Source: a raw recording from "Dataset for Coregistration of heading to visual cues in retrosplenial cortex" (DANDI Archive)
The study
Awake mice are head-fixed under a two-photon microscope inside an air-floated circular chamber with visual cues on its wall. A motor turns the chamber and the mouse walks along with the floor, so its heading relative to the cues changes while its head stays still. The authors ask how retrosplenial cortex relates heading to visual landmarks.

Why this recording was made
It is one of many, covering local neurons or incoming axons; nobody chose it for what it shows. Male mouse SKKS094 (Slc17a7-Cre); identical cues on opposite walls; lights on or off not recorded. One fluorescence panel: axons and boutons in retrosplenial cortex from the anterodorsal thalamic nucleus, virally labelled with GCaMP (6s in the file, 7b in the paper), brighter when an axon is active. Chamber still 0-3.8 s (heading about 90°), turning 3.9-24.3 s (about 18°/s), still 24.4-29.3 s (about 99°), turning 29.4-53.7 s (about 19°/s); back at the starting heading at 23.7 and 48.0 s. 180 frames, 0.3 s apart, each averaging 3 raw frames; 1.09 µm pixels (2x2 binned), field about 414 µm. Lightly smoothed, fixed contrast, no motion or bleaching correction. Timing assumes 10 raw frames/s.
Question: does the fluorescence of individual axons and boutons change during the clip, where and when, and does any change relate to chamber movement or heading?

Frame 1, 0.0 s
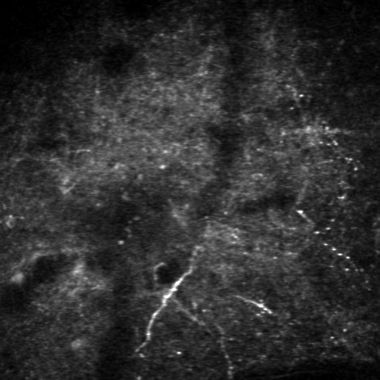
Head-direction neurons of the anterodorsal thalamus send axons into retrosplenial cortex, where their boutons release glutamate, largely onto dendrites in the superficial layers. In other work, each such neuron fires most around one preferred heading, and vestibular, motor and visual signals keep that preference aligned with the world. Here the head is fixed, so turning the chamber removes normal vestibular drive, leaving walking and wall cues, if lit, to update the signal. Identical cues on opposite walls make the view ambiguous between headings 180° apart. Spikes invading a bouton open calcium channels, and GCaMP reports that calcium, outlasting the spikes by a second or so.

The chamber is now still, at about 90°. A thick process gives off thinner branches and is probably a labelled axon trunk, while beaded rows nearby look like strings of boutons along thin axons. The diffuse, grainy signal between them is probably many finer axons too dense to resolve, and the dark bands and round gap are probably blood vessels and an unlabelled cell or vessel. Bright boutons may be active, or may simply hold more indicator or resting calcium; one frame cannot separate these. A heading-tuned axon should brighten and fade as the chamber turns, ideally at the same heading on both rotations.

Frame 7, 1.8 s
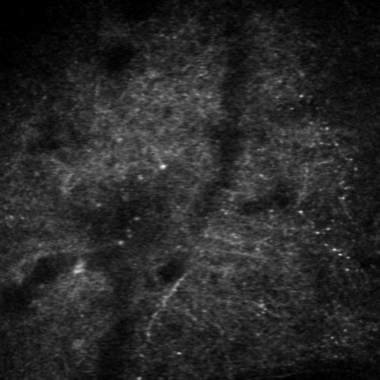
Thalamic axons that fired before or at the start of recording fall quiet while the chamber stands still, so neither movement nor a change of heading can explain the loss. The thick trunk loses about 70% of its added signal within 1.8 s, along a smooth decay with a time constant near 1.3 s, which is what GCaMP shows when calcium clears after spiking stops. Its upper continuation and side branches sink into the background first, while its brighter middle stretch stays visible, and the nearby oblique axon fades alongside.

The fine-axon haze dims too, by roughly a seventh, so the decline probably involves many unresolved axons as well as these few. Almost nothing brightens in exchange, although a shift in depth should bring some fibres into focus as others leave. One isolated bouton and several other small boutons keep both position and brightness, which argues against bleaching and against a large depth change. Falling activity is therefore the better reading. A mouse standing still may simply drive these neurons less, but walking and arousal are not measured, and this early dimming should not be taken as heading tuning.

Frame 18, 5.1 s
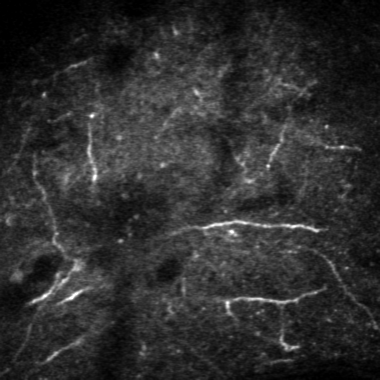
Many thalamic axons fire soon after the chamber starts to turn. While it stood still, the fine-axon haze kept fading until about 4.2 s. About half a second after rotation begins, the haze rises, and by 5.1 s it is about a quarter brighter. Long smooth shafts and branch points across the field are already at a third to half of full strength at 4.8 s and stronger at 5.1 s, where almost nothing was visible before.

GCaMP can rise this fast when spikes invade an arbor. At 4.8 s the isolated bouton and other steady boutons have kept their brightness, and the boutons along one edge brighten rather than vanish, so a rise in firing explains the change better than a jump in focus. The isolated bouton does dim at 5.1 s, when the image is also displaced by almost two microns, so the tissue probably moved as the mouse began to walk, and a small depth change may add to what appears.

Heading has changed only about 15°, and axons with different preferred headings should not all switch on at once. Walking, moving wall cues or arousal could recruit them broadly. Movement onset and this change coincide, but heading tuning is not shown; the same axons would need to return at this heading on the second rotation.

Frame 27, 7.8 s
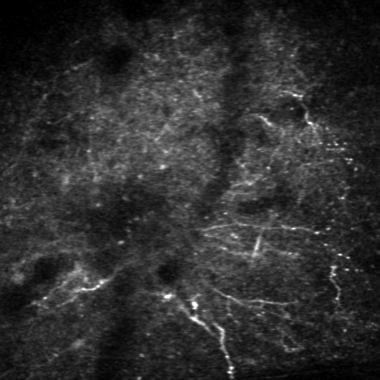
One set of axons falls quiet as another becomes active, the pattern expected when thalamic head-direction neurons hand activity over as heading changes. The long shafts and their side branches stay bright until about 6.0 s, then fade in place over the next two seconds, a plausible rate for GCaMP calcium decay. Between 6.9 and 7.8 s, after about 45-60° of turning, different axons light up: a thick beaded axon below the round gap, an axon on the far side of the vessel shadow that rises with it, a short oblique segment, and curved branches farther off. Boutons along one edge of the field had already brightened by 6.0 s.

The vessel shadows, fine-axon haze and several boutons stay put during this exchange, which favours changing activity over a depth shift. The shafts that appeared together could be branches of one or a few neurons with similar preferences. Movement in depth is not excluded, and one pass cannot establish tuning. If heading drives them, the first set should return soon after 30 s and the second near 32 s.

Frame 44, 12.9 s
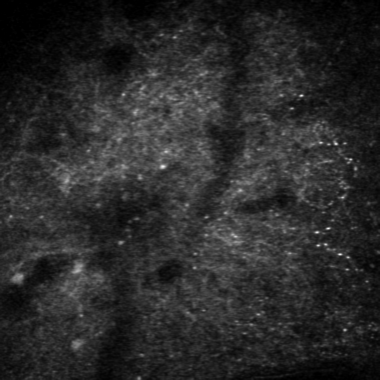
The handover continues: the axons active at 7.8 s fall quiet and another group takes a brief turn. The thick beaded axon beside the round gap, the branched fibres and the short oblique segment fade in place, mostly by 10.2 s, as expected if firing stopped and GCaMP's calcium signal decayed. By 9.6 s, after about 100° of turning, a forked axon far across the field has lit up, along with a fainter fibre near the vessel shadow. The fork stays bright to about 11.1 s and is nearly gone by 12.9 s, when no long shaft stands out.

Boutons along one edge stay bright throughout, so they are either active over a broad range or simply rich in indicator or resting calcium. Their stable positions, and those of the vessel shadows, favour sequential activity over a depth shift. These brief turns fit narrow heading preferences, but time and heading advance together here. A heading-tuned fork should return around 34-36 s.

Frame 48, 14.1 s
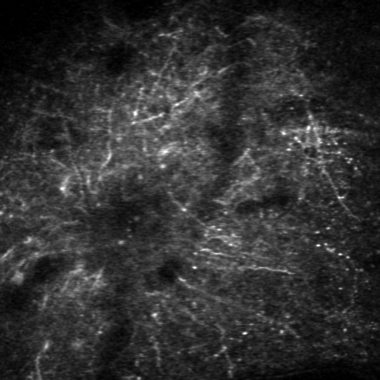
After about 10 s of steady turning, roughly 180° from the starting heading, a large population of axons becomes active within about a second. The rise is staggered: a short fibre at one side strengthens by 13.5 s, a beaded, branching axon among the edge boutons appears at 13.8 s, and long shafts fill the field at 14.1 s. A rigid focus jump should reveal them together, and the vessel shadows, isolated bouton and several other boutons stay put. Some blurred glows soften as sharp fibres emerge, so a small depth change may still contribute.

The forked axon that took its turn from about 9 to 11 s lights up again here, in the same place. It therefore fires at about 80-115° and again near 185°, after only a few seconds, which one narrow heading preference does not explain.

The surge recalls the one at 5.1 s, but the chamber was already turning steadily, so rotation onset is not required. A change in gait or arousal could recruit axons this broadly. The opposite-wall cues would present a similar view after 180°, but that link is a guess. Heading-driven axons should return near 38.5-39 s.

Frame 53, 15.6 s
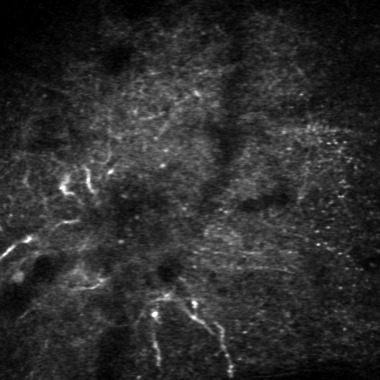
Axonal activity narrows: the broad population that surged at 14.1 s falls quiet while a smaller group becomes active and stays so. Two beaded axons below the round gap, with bright spots that are probably boutons, rise between 14.1 and 14.7 s and remain bright at 15.6 s. Short thick segments and an oblique axon at the opposite side strengthen with them. Long shafts elsewhere, including the one among the edge boutons, fade in place over about a second, a plausible rate for GCaMP calcium decay.

One of these two axons is the thick beaded axon active at 7.8 s: its shaft and boutons reappear point for point, and so does the partner beyond the vessel shadow that lit up with it then. Its neuron, or neurons sharing its drive, thus fired near 60° and again near 200°, which does not fit one narrow heading preference.

The two groups overlap at 14.4 s, then change in opposite directions while the vessel shadows and many boutons stay put, which favours changing activity over a sudden focus jump. The chamber turns steadily, from about 180° to 210° past the start, so movement onset is not involved. If tuned to heading, the thick segments and the second beaded axon should return near 39-40 s.

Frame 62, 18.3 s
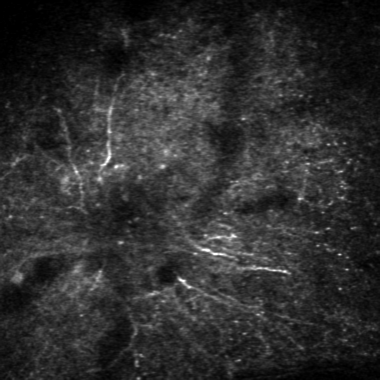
The axonal handover continues: the group active at 15.6 s falls quiet and, after a lull, other axons become active. The beaded axons below the round gap, the thick segments and the oblique axon dim in place over one to two seconds, consistent with GCaMP calcium decay after firing stops. A fibre beside the edge boutons takes a short turn, brightest near 16.5 s. By 18.0 s, shafts beside the round gap light up, and a long shaft near the faded thick segments strengthens through 18.3 s, about 260° past the start.

Both sets of shafts had already taken part in the surge at 14.1-14.4 s, in the same positions. They brighten here without the rest of that population, so the surge joined axons that can also fire separately, and these ones fire at headings about 75° apart. That favours renewed firing over a depth shift, as does the steadiness of several small boutons. Yet a faint oblique fibre dims as brighter stretches appear near its end, so some depth change cannot be excluded. Rotation is steady, so movement onset is not the trigger. Heading-tuned shafts should return near 42.5-43 s.

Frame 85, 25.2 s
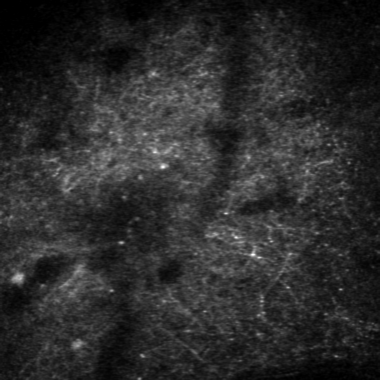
Axonal activity keeps passing between groups, and several axons return too soon for a single narrow heading preference. The shafts bright at 18.3 s fade by 19.5 s, as a row of boutons at one edge lights up, a row that was also bright in the 14.1 s surge. At 20.7 s the thick beaded axon below the round gap fires weakly for the third time, near 305° after about 60° and 200°. By 21.6 s several of the original shafts brighten again in place, about 60° further round; this is their third turn too. Gait or arousal could drive these neurons in bouts.

At 24.0 s, just past the starting heading, a horizontal fibre and a forked axon beyond the round gap are bright instead, and the region beside the round gap lacks its opening oblique axon and trunk. Both newcomers fade to about a third by 25.2 s, although the chamber has stopped and heading is fixed. A purely heading-tuned neuron should keep firing, so movement, a drifting internal heading or adaptation may matter. The fine-axon haze also starts to sink once the chamber stops, while the isolated bouton does not, so the loss is probably of activity across many axons.

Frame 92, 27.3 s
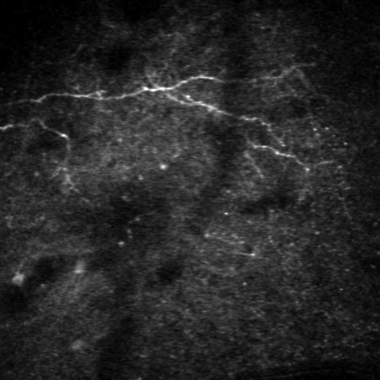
A branched thalamic axon fires in a burst while the chamber stands still, so neither rotation nor a change of physical heading triggered it. A long shaft, its forks and separate stretches at either side were dark at 25.8 s, bright by 26.4 s, strongest around 26.7-27.0 s and slightly dimmer by 27.3 s. GCaMP can rise this fast when spikes spread through an arbor. The shared time course suggests branches of one neuron, or a few firing together.

The isolated bouton keeps its brightness, the frame hardly shifts and the main shaft appears sharp rather than emerging from blur, which favours activity over a depth change. Meanwhile the distant fork, oblique fibres and fine-axon haze go on fading, as the haze did in the opening still period, so most labelled axons seem to quieten when the chamber stops and this arbor is an exception.

The arbor was silent at this same heading about a second earlier, so physical heading alone cannot explain its onset. A drifting internal heading signal, or a change in arousal or the animal's own movement, could; none is measured here. In head-fixed rats, such neurons can also fire in bursts after rotation in darkness ends (PMC9770022), but there the head itself had turned.

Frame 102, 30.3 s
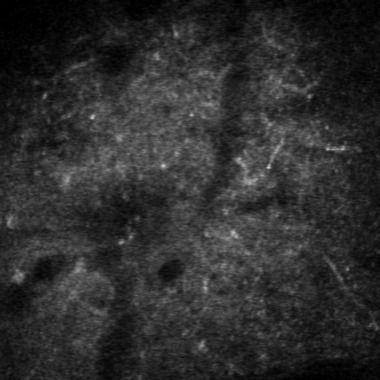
The branched arbor's burst ends while the chamber is still. Its shafts and forks dim together in place from 27.3 s, with a time constant near 1.1 s, leaving only faint traces by 28.8-29.4 s, consistent with GCaMP calcium decay once spiking stops. The fine-axon haze settles at the low level of the opening still period, about a fifth below its level during turning, while the isolated bouton keeps its brightness.

Within half a second of rotation restarting, the haze climbs again, as it did at the first onset. Labelled axons as a population are thus brighter when the chamber moves, whether through walking, moving cues or arousal.

By 30.0-30.3 s part of the 5.1 s group is back, at nearly the same heading (15-20° past the start). The bent axon beside the vessel shadow and short axons near the far edges reappear in the same places, absent in between. Heading could explain this, but so could rotation onset, which both moments share. The brightest shafts of 5.1 s, including the long one beyond the round gap, have not returned, so the match is partial. The isolated bouton dims briefly at 30.3 s and the frame shifts, so tissue movement as the mouse starts walking may hide or add some fibres.

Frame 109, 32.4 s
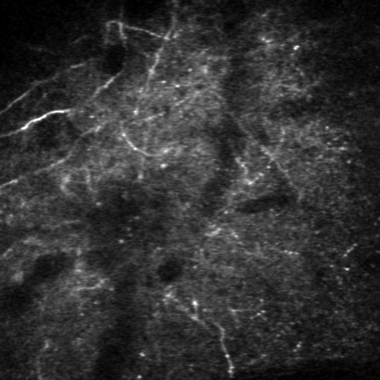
Thalamic axons become active in at least three successive groups early in the second turn. The bent, beaded axon by the vessel shadow strengthens to about 31.2 s, as do the short axons near the far edges, and they then fade in place. They belong to the group seen at 5.1-6.0 s, so they fire near 15-40° on both turns, a fair match for a heading preference.

Between 31.2 and 31.8 s long shafts and a curved fibre light up on the other side of the vessel and stay bright; they are not the shafts of 5.1 s. With them comes the forked axon of the first turn, here near 45° past the start instead of about 80-115° and 185°. The thick segments that fired near 200° glow weakly at the same moment. By 32.4 s the beaded axon below the round gap has risen too, at about 60°, as it did at 7.8 s, though it also fired near 200° and 305°.

These axons are recognisable by their shape and boutons. One group keeps its heading between turns while others do not, which is hard to explain by a single shift of the internal compass. The isolated bouton and round gap persist, favouring activity, although some haze sharpens into boutons and a slight depth change may contribute.

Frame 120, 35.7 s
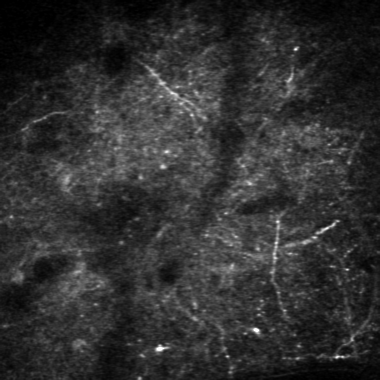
The thalamic handover continues, and axons that can be recognised from the first turn do not keep one heading. The beaded axon below the round gap peaks at 33.0-33.6 s (about 70-80° past the start), then its shaft and boutons dim together, leaving only a trace by 35.7 s. This is the axon of 7.8 s, now roughly 20° later, which a lagging internal heading could allow; but it also fired near 200° and 305°, so the match may be chance. The row of boutons that brightens around 33.6 s, near 80°, is the row that lit up near 190° and 285° on the first turn. The long shafts beyond the vessel shadow fade gradually, and a fibre along the elongated vessel shadow is active only briefly around 34.2-34.5 s.

Between 35.1 and 35.7 s a long shaft, an adjoining oblique stretch, a fibre at the field edge and several bright boutons appear, near 125°. They were not seen on the first turn, and the first-turn fork, expected about now, is not among them. The isolated bouton and several others hold position and brightness, favouring activity.

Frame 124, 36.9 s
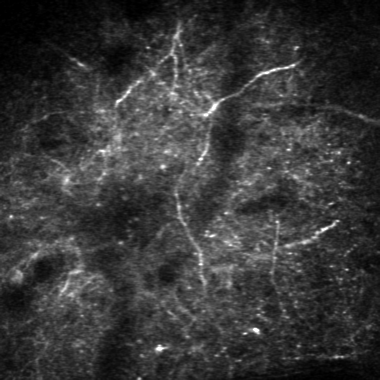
A branched thalamic arbor switches on as the axons active before it fall quiet, another step in the handover. Its parts were dark at 36.3 s. By 36.6 s a fork, the thick branch point beside the elongated vessel shadow and shafts leading away from it have appeared, and all brighten through 36.9 s. This shared, sub-second rise probably means one neuron, or a few similarly driven ones, fired a burst that invaded many branches. The fine-axon haze rises with it, so many unresolved axons probably joined in.

The oblique axon crossing this region fades in place over the same second, and the small boutons nearby keep their positions, which favours activity over a large depth shift. Some depth change may still contribute, as fibres around the far dark gap sharpen. The long shaft seen at 35.7 s dims while the oblique stretch beside it stays bright, so they probably belong to different axons.

Heading is about 140-150° past the start. The arbor was dark when the first turn passed this heading near 12 s, and it took no part in the surge at 14.1 s. Heading alone therefore does not explain its firing.

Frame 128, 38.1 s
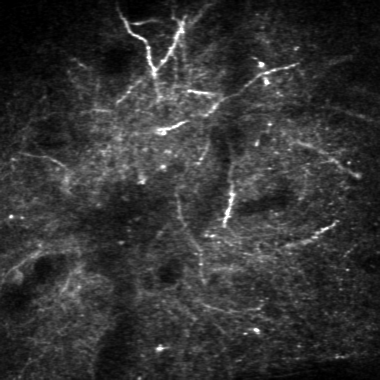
Another thalamic group takes over: the arbor that fired around 36.9 s quiets while a different set of axons becomes active. The new set is faint at 37.2 s and climbs to 37.8-38.1 s: a V-shaped axon beyond the old fork, two short segments by the thick branch point, a shaft along the elongated vessel shadow and a pair of large swellings, probably boutons. Meanwhile the thick branch point, its descending branch and the long central shaft dim in place, as expected when spiking stops and GCaMP's calcium signal decays.

The fine-axon haze reaches its brightest level so far at 37.2 s and then sinks by 38.1 s, so the handover rides on a burst of activity shared by many unresolved axons. The two sets of resolved axons overlap, even interleaving around the fork, and change in opposite directions while the isolated bouton and several others stay bright, which favours a change in firing over a drift in depth.

Rotation is steady, so its onset is not the trigger; a change in gait or arousal could be. At about 155-170° past the start, this set fires where it was silent on the first turn, and it is not part of the 14.1 s surge. No single heading preference accounts for that.

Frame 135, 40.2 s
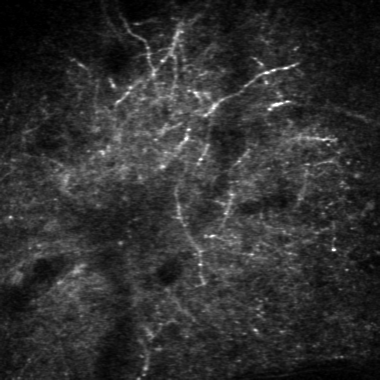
Thalamic axons hand over again, and the arbor that fired around 36.9 s fires a second time. Its thick branch point, the shaft leading away from it, the descending branch and probably the long central shaft dim further to 38.7 s, recover by 39.0 s, are strong at 39.6 s and weaken by 40.2 s. Two bursts about 2.5 s and 50° apart do not fit one narrow heading preference; bursts tied to gait or arousal could produce them.

Meanwhile the V-shaped axon, the vessel-side shaft and the paired swellings fade in place, consistent with GCaMP calcium decaying after firing slows. New beaded segments light up, as does an axon below the round gap, around 200-210° past the start. It lies close to one of the axons that fired at this heading at 15.6 s, but its course and boutons differ, so it is another axon; the thick segments that fired then are dark too. The first-turn group therefore fails to return at its heading.

Opposite changes in neighbouring axons, with the isolated bouton steady, favour firing over rocking in depth.

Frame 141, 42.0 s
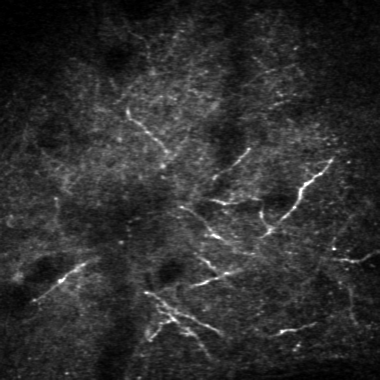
Thalamic axons hand over in two steps: the arbor that burst around 39.6 s falls quiet, then a large new group fires almost together. The arbor's branch point, shafts and descending branch, with the long central shaft, dim in place from 40.2 s to faint traces by 42.0 s, as expected when GCaMP's calcium signal decays. A few axons start early, by 40.5 s: short segments beside the far dark gap and an oblique axon by the vessel shadow. Between 41.4 and 41.7 s the rest light up, including crossing shafts beside the round gap and several arms of the branched axon below it. A thick axon at the far dark gap, faint beforehand, is still brightening at 42.0 s.

The stable round gap, vessel shadows and several boutons favour synchronized firing, although a slight blur and sideways shift at 41.1 s suggests the tissue moved just before.

Heading is about 240° past the start. The crossing shafts beside the round gap are not those that fired near 260° at 18.3 s: they run at a different angle, and none of this group stood out on the first turn. Such broad recruitment again exceeds one narrow preference.

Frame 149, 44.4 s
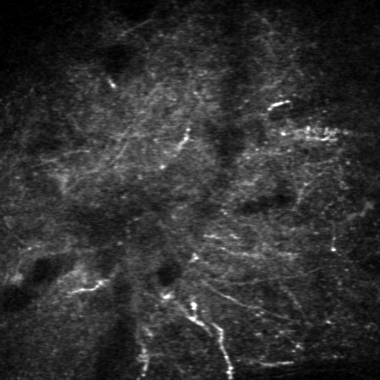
The thalamic axons hand over once more. The group that fired near 41.7 s falls quiet gradually: the crossing shafts beside the round gap, the branched axon below it and the thick axon by the far dark gap dim in place, mostly by 43.5 s, as GCaMP would after spiking stops. The thick beaded axon below the round gap appears between 42.9 and 43.2 s, peaks near 44.1 s and is still bright, so its neuron probably fires on; its partner beyond the vessel shadow lights up with it. At 44.1-44.4 s a cluster of boutons near the far edge lights up, along with short segments nearby.

The beaded axon is the one seen at 7.8, 15.0, 20.7 and 33.3 s, so it has now fired near 60°, 200°, 305°, 75° and 265-290°. The cluster, at about 290°, includes the bouton row seen at 19.5 s near the same heading, but that row also fired near 80° and 190°. Repeated firing at scattered headings argues against one narrow preference. The shafts of 18.3 s, due near 42.5-43 s if tuned, did not come back.

The isolated bouton persists, favouring activity, but the elongated vessel shadow broadens and darkens as faint fibres emerge, so depth may have shifted slightly.

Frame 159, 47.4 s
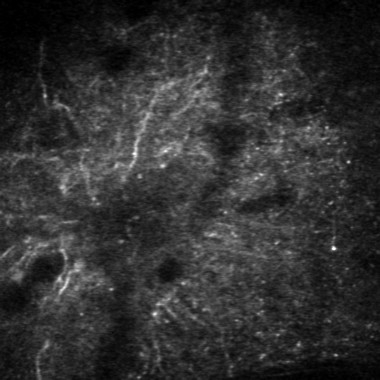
Thalamic activity passes to another group late in the turn, with rapid onsets and slower fades, as expected if spiking starts quickly and GCaMP's calcium signal decays over a second or two. The thick beaded axon below the round gap dims in place from 45.0 s to a trace by 47.4 s, and the far-edge boutons and short segments fade with it. Meanwhile a long curved shaft, a kinked axon near the field edge and a fibre curving around the far dark gap have appeared by 45.0 s. The shaft strengthens further and stays bright through 46.8 s, longer than most axons here, so its neuron probably keeps spiking. By 47.4 s a thick segment at that gap and fine arms below the round gap have joined.

The curved shaft's turn spans the heading (about 320°) where first-turn shafts rebrightened at 21.6 s, but it follows a different course and is another axon. The shafts of 21.6 s do not return, so heading again fails to predict which axons fire. The steady isolated bouton and round gap favour firing, though the dark gap's sharper outline and the late change in fine fibres leave depth drift possible.

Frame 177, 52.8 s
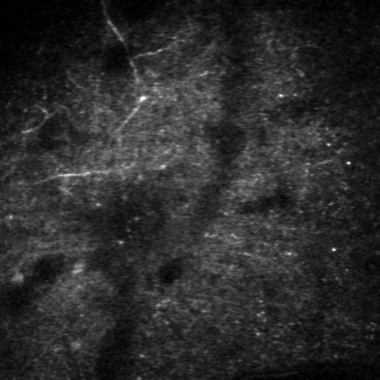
Thalamic axons fire in two further bouts, separated by a lull during steady turning. By 48.3 s, just past the starting heading, an oblique shaft and a long, branching horizontal fibre light up beyond the round gap, then mostly fade by 50.1 s. Thick segments near the far dark gap and the second beaded axon below the round gap last longer, bright at 49.2 s and dimming in place to 51.9 s with the older curved shaft, as GCaMP calcium would decay once spiking slows.

The thick segments and this beaded axon are the pair that fired together at 15.3 s, near 205°. They now fire near 10-25°, roughly 180° away, and they stayed dark near 200° on this turn. A flip between the two identical cues could produce that, but other recognised axons have not moved by 180°, so a link is only a guess.

By 52.8 s, about 90° past the start, a different set has appeared: a long shaft, a side branch, a forked axon and a straight horizontal axon. The stable round gap and vessel shadows favour firing, though a small depth shift remains possible. This third pass weakens simple heading tuning: long shafts bright near 50° at 31.8 s are absent at 51.0 s, and the beaded axon that peaked near 75° at 33.3 s is not evident now.

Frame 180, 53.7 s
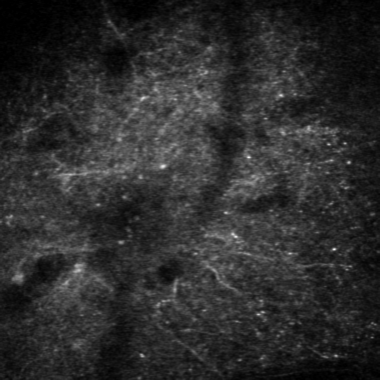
Thalamic axons hand over once more as the second turn ends. The long shaft, its side branch, the forked axon and the straight horizontal axon dim in place through 53.7 s, consistent with GCaMP calcium decay after spiking slows. Between 53.4 and 53.7 s a different set appears: a branched axon below the round gap, a kinked axon beside it, thin fibres toward the far edge and a row of boutons beyond the vessel shadow.

Several small boutons blur around 53.4 s but are back in place by 53.7 s. The plane therefore probably returned close to that at 52.8 s, favouring firing, though one frame cannot show whether it lasts.

Heading is about 105° past the start. The kinked axon is the oblique shaft that fired at 48.6 s near 10°, and the bouton row has fired near 80°, 190° and 290°, so neither shows one narrow preference. The small axon below the round gap is not the one active near 205° or 240°. Overall, axons fire in sequential bouts during rotation and stillness, the same axons recur at scattered headings, and consistent tuning is not shown.

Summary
Anterodorsal thalamic neurons send axons into retrosplenial cortex. Spikes invading their branches and boutons let in calcium, which GCaMP reports with a fast rise and a fade of a second or two. In other work, head-direction neurons each fire around one preferred heading. Here, labelled axons lit up and faded in overlapping groups. The trunk bright at 0.0 s faded while the chamber stood still. Soon after rotation began, shafts appeared across the field (5.1 s), then smaller groups took turns until a broad surge at 14.1 s, and others followed to about 24 s. At rest most axons and the fine-axon haze dimmed, but one branched arbor fired at 26.4-27.0 s. During the second turn one arbor fired at 36.9 and again at 39.6 s, and a large group at 41.7 s; turnover continued to 53.7 s. Several axons are recognisable by shape and recur: one beaded axon fired five times. Steady boutons and opposite changes in neighbouring axons favour changing activity. Tissue movement near 5.1 and 30.3 s was brief, although small depth changes cannot be excluded.

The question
Yes for change; partly for movement; no clear link to heading. Individual axons and boutons change across the field, during rotation and stillness (compare 0.0, 14.1, 30.3, 40.2 and 53.7 s). The fine-axon haze is about a fifth dimmer in both still periods and rises within about a second of both rotation onsets. It also rises at rotation onset in two other recordings, one from this mouse. Individual bursts need no movement, as at 26.4 s. The bent axon and short fragments of 5.1-6.0 s return near 15-40° at 30.3-31.2 s, a fair heading match that shares rotation onset. Most recognisable axons do not keep one heading: the beaded axon fired near 60°, 200°, 305°, 75° and 285°; the fork near 110°, 185° and 45°; the edge bouton row near 190°, 285°, 80° and 290°; the thick segments near 205° and 20°. The first-turn shafts of 18.3 s and the arbor of 36.9 s appeared on one turn only. Across all axons, patterns were no more alike at matching headings than expected by chance. Two turns cannot rule out tuning to a drifting internal heading.

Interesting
1. One beaded axon fired at 7.8, 15.0, 20.7, 33.3 and 44.1 s at scattered headings, each time with the same partner axon. Its neuron may not be a head-direction cell (54% of mouse anterodorsal cells met that criterion in PMC10932540), the internal heading may drift, as it does without visual cues (PMC10060160), or turning may degrade tuning: rat cells under disorienting rotation kept firing without direction specificity (PMC9770022). I am confident of the recurrence, not its cause. Record many turns with lights known and decode internal heading.

2. The fine-axon haze falls when the chamber stops and rises when it turns. Walking, moving cues or arousal may set the overall drive of this input. I am fairly confident of the change, less of its cause, as small depth changes accompany walking. Track paws and pupil, and co-express a calcium-insensitive red marker.

3. A branched arbor fired at rest (26.4-27.0 s) after being dark at the same heading, and another fired twice 2.5 s apart (36.9 and 39.6 s). Bursts may follow an internal signal or small movements. I am fairly confident of the rises, unsure of the cause. Decode a simultaneously recorded heading-cell population and track posture.

